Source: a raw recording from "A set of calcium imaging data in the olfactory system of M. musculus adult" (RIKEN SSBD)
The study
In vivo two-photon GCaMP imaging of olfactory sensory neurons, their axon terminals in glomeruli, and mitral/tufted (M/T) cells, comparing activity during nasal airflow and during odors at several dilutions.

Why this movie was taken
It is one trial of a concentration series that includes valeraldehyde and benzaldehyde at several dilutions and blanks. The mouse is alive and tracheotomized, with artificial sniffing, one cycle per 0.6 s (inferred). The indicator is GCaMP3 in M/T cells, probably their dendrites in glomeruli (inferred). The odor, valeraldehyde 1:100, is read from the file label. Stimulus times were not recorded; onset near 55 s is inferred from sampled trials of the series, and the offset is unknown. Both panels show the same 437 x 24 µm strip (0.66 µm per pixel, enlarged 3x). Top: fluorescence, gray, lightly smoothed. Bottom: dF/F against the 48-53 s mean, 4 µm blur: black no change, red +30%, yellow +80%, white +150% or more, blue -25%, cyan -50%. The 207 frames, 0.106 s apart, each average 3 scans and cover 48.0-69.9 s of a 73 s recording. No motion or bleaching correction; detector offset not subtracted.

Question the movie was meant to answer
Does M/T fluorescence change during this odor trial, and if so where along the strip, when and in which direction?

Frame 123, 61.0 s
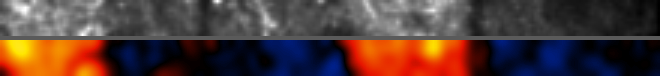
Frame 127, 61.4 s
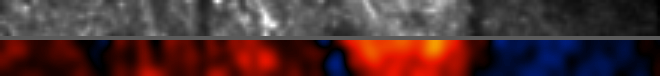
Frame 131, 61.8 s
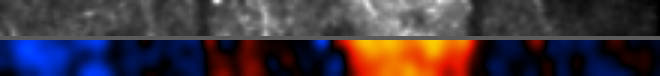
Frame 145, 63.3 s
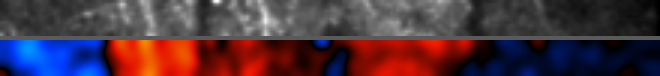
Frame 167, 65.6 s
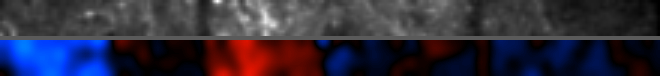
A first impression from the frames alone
Surround suppression ends with the collapse of the distant excited group while the adjacent group stays active. Seen: the bright-process compartment is low during odor and jumps to about 10-15% above baseline at 61.4 s, just as the end group collapses. The excited group directly beside it is still at about 30-55% and pulses for seconds more. Inference: if the adjacent active glomerulus caused the suppression through local lateral inhibition, suppression should have continued while that group stayed active. The timing instead favours the odor's presence, loss of this compartment's own sensory input, or long-range inhibition linked to the end group. The gradual easing before 61 s means the coupling is not strictly all-or-none.

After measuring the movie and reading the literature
Silenced smell-circuit dendrites recover when the odor stops
In one mouse, dendrites that go quiet during an odor recovered at about the same moment in three of three valeraldehyde trials, probably when the odor ended, and in one of those trials the strongly excited neighbor stayed active for seconds longer, so that neighbor's activity alone is unlikely to explain the quieting.

What cannot be tested here comes first: there is no valve record, no sensory-axon or glutamate signal, no silencing, and one mouse. The cause of the suppression is therefore untested, and the odor's end is inferred.

A mitral/tufted compartment containing a bright process falls about 27% below baseline during valeraldehyde 1:100, eases to -15%, then recovers within one sniff at about 61.3 s. The step, +0.24, is twice the largest null step (0.115). The distant end group collapses in the same sniff, beginning about two frames earlier. The adjacent group still averages +62% for nearly two seconds and half-decays at about 64.2 s. The main observation is real, but the first gap is hardly suppressed in this movie and the apparent overshoot is mostly sniff phase.

The suppressed compartment recovers at 61.14-61.25 s in 3 of 3 valeraldehyde trials. At 1:2700 the end group is not excited, and at 1:300 it is back at baseline by 59 s, yet the compartment stays 18-21% down until then. The end group's activity is thus not needed (2 of 3). The blank shows no step at that time.

The case against the adjacent group is thinner. Only the main trial (1 of 4 odor trials) shows recovery with that group still strongly active; in the others it falls near 61 s too. It leads the suppression at onset by 0.2-0.3 s in all three valeraldehyde trials, and predicts the 1:300 trial better than an odor window (held-out R2 0.80 against 0.48), but fails on 1:100 and 1:2700 (-0.02, -2.04). Suppression also eases as the excited groups adapt, which adapting input or adapting inhibition would both give.

Benzaldehyde does not repeat the pattern: weak suppression ended before 61 s, followed by a 35% overshoot, and the odor-window model fails there (-0.32). The claim is limited to valeraldehyde in this mouse.

Valeraldehyde also removes most of this compartment's airflow rhythm, which returns near its usual phase (3 of 3). That suits loss of its own airflow-driven input, but equally broad inhibition from unseen glomeruli.

Averaging limits timing to about a sniff but cannot create a three-second difference; the narrow strip hides other sources.

The nearest paper opened, PMC8059884, already ties mitral/tufted suppression to reduced glutamate and finds no widespread surround inhibition; PMC11908152 argues for interglomerular inhibition. What remains new is one trial's dissociation. The probable source, Iwata et al. 2017, could not be read and may plot it.

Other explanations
(a) Ongoing local inhibition from group A alone. For: A leads at onset (3 of 3 valeraldehyde); depth eases with A; A falls near 61 s in Var300, Var2700 and Bz8100; best held-out predictor of Var300. Against: A +0.63 with BP +0.11 after odor in Var100; BP -0.18 with A only +0.07 in Var2700; held-out R2 -0.02 (Var100) and -2.04 (Var2700). Caveat: A's sniff phase is shifted about 155 degrees after odor in Var100, so different cells or inputs may drive it. 12%.

(b) Long-range inhibition from the end group. For: in Var100 E drops two frames before BP rises, and E fits BP best in that trial (0.94). Against: Var2700 and Var300 keep BP suppressed without E excited; Bz8100 has strongest E and weakest suppression. 4% as the general cause.

(c) Inhibition from many glomeruli, including unseen ones. For: fits the shared timing, and known in print; weak inhibition from many glomeruli is reported (PMC6367436). Against: nothing here tests it. 32%.

(d) Offset rebound masking continued inhibition from A. For: +0.35 overshoot after benzaldehyde. Against: after valeraldehyde BP is +0.09, +0.02, -0.01, with no deficit where A stays high. A rebound of the right size in Var100 only is not excluded. 6%.

(e) Motion, brightness or valve-flow artefact. Against: small shifts, opposite signs in neighboring regions, no blank step. 1%.

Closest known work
PMC8059884 (opened): nearest. Dual imaging of glutamate and M/T calcium finds M/T suppression nearly always accompanied by reduced glutamate, and no evidence of widespread surround inhibition around excited glomeruli. Same: the idea that suppression reflects the glomerulus's own reduced input. Different: it measures glutamate directly; the passages I read do not use a neighbor outlasting suppression. Left as new: one trial with that dissociation.

PMC6367436 (opened): by optogenetic mapping, strong lateral inhibition is scarce, weak inhibition is commoner, and inhibitory spots are spread without regard to distance up to 1 mm. Same: adjacency does not predict inhibition. Different: stimulation and spikes, not odor offset. Also supports rival (c).

PMC11908152 (opened): suppression correlates with excitation across concentrations (r=-0.67), read as interglomerular inhibition. Supports rival (c); magnitude, not offset timing.

PMC7335155 (opened): antagonism in sensory neurons; inhibitory responses easier to detect in glomeruli. Supports loss of input; not M/T.

PMC13116878 (opened): basal glomerular activity depends on airflow-driven sensory input.

Inagaki et al. 2020, Cell Reports (reference only): sensory-neuron inhibition; not read.

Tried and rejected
- My first draft counted Bz8100 as a repeat of the recovery. Wrong: BP was already at +0.01 before the step, which is an overshoot.
- First gap as part of the suppressed compartment in this movie: rejected, G1 +0.07 to -0.07.
- End group as necessary source: rejected by Var2700 and Var300.
- Valve or flow switching alone: no BP step at 61 s in the blank. Not rejected for G1 or E, which shift there.
- Motion: small; first attempt failed on a function argument, rerun in a check.
- Sniff-by-sniff inhibition of BP by A: in Var100 after odor they are in antiphase, but BP is within 9 degrees of its baseline phase and at 0.13 against 0.12 amplitude; A shifted.
- Within-odor correlation as a source test: uninformative, signals share a trend.
- Onset order: A before BP (3 of 3 valeraldehyde), not decisive.
- Processing: frames average 3 scans (0.106 s) and half-recoveries use a 0.64 s running mean, so orders within about a sniff are unreliable. Smoothing could not produce A outlasting BP by about 3 s. The movie is an excerpt (48-69.9 s) of a 24 um strip: unseen glomeruli and ROI mixing of several cells remain possible, and detector offset makes percentages too small.

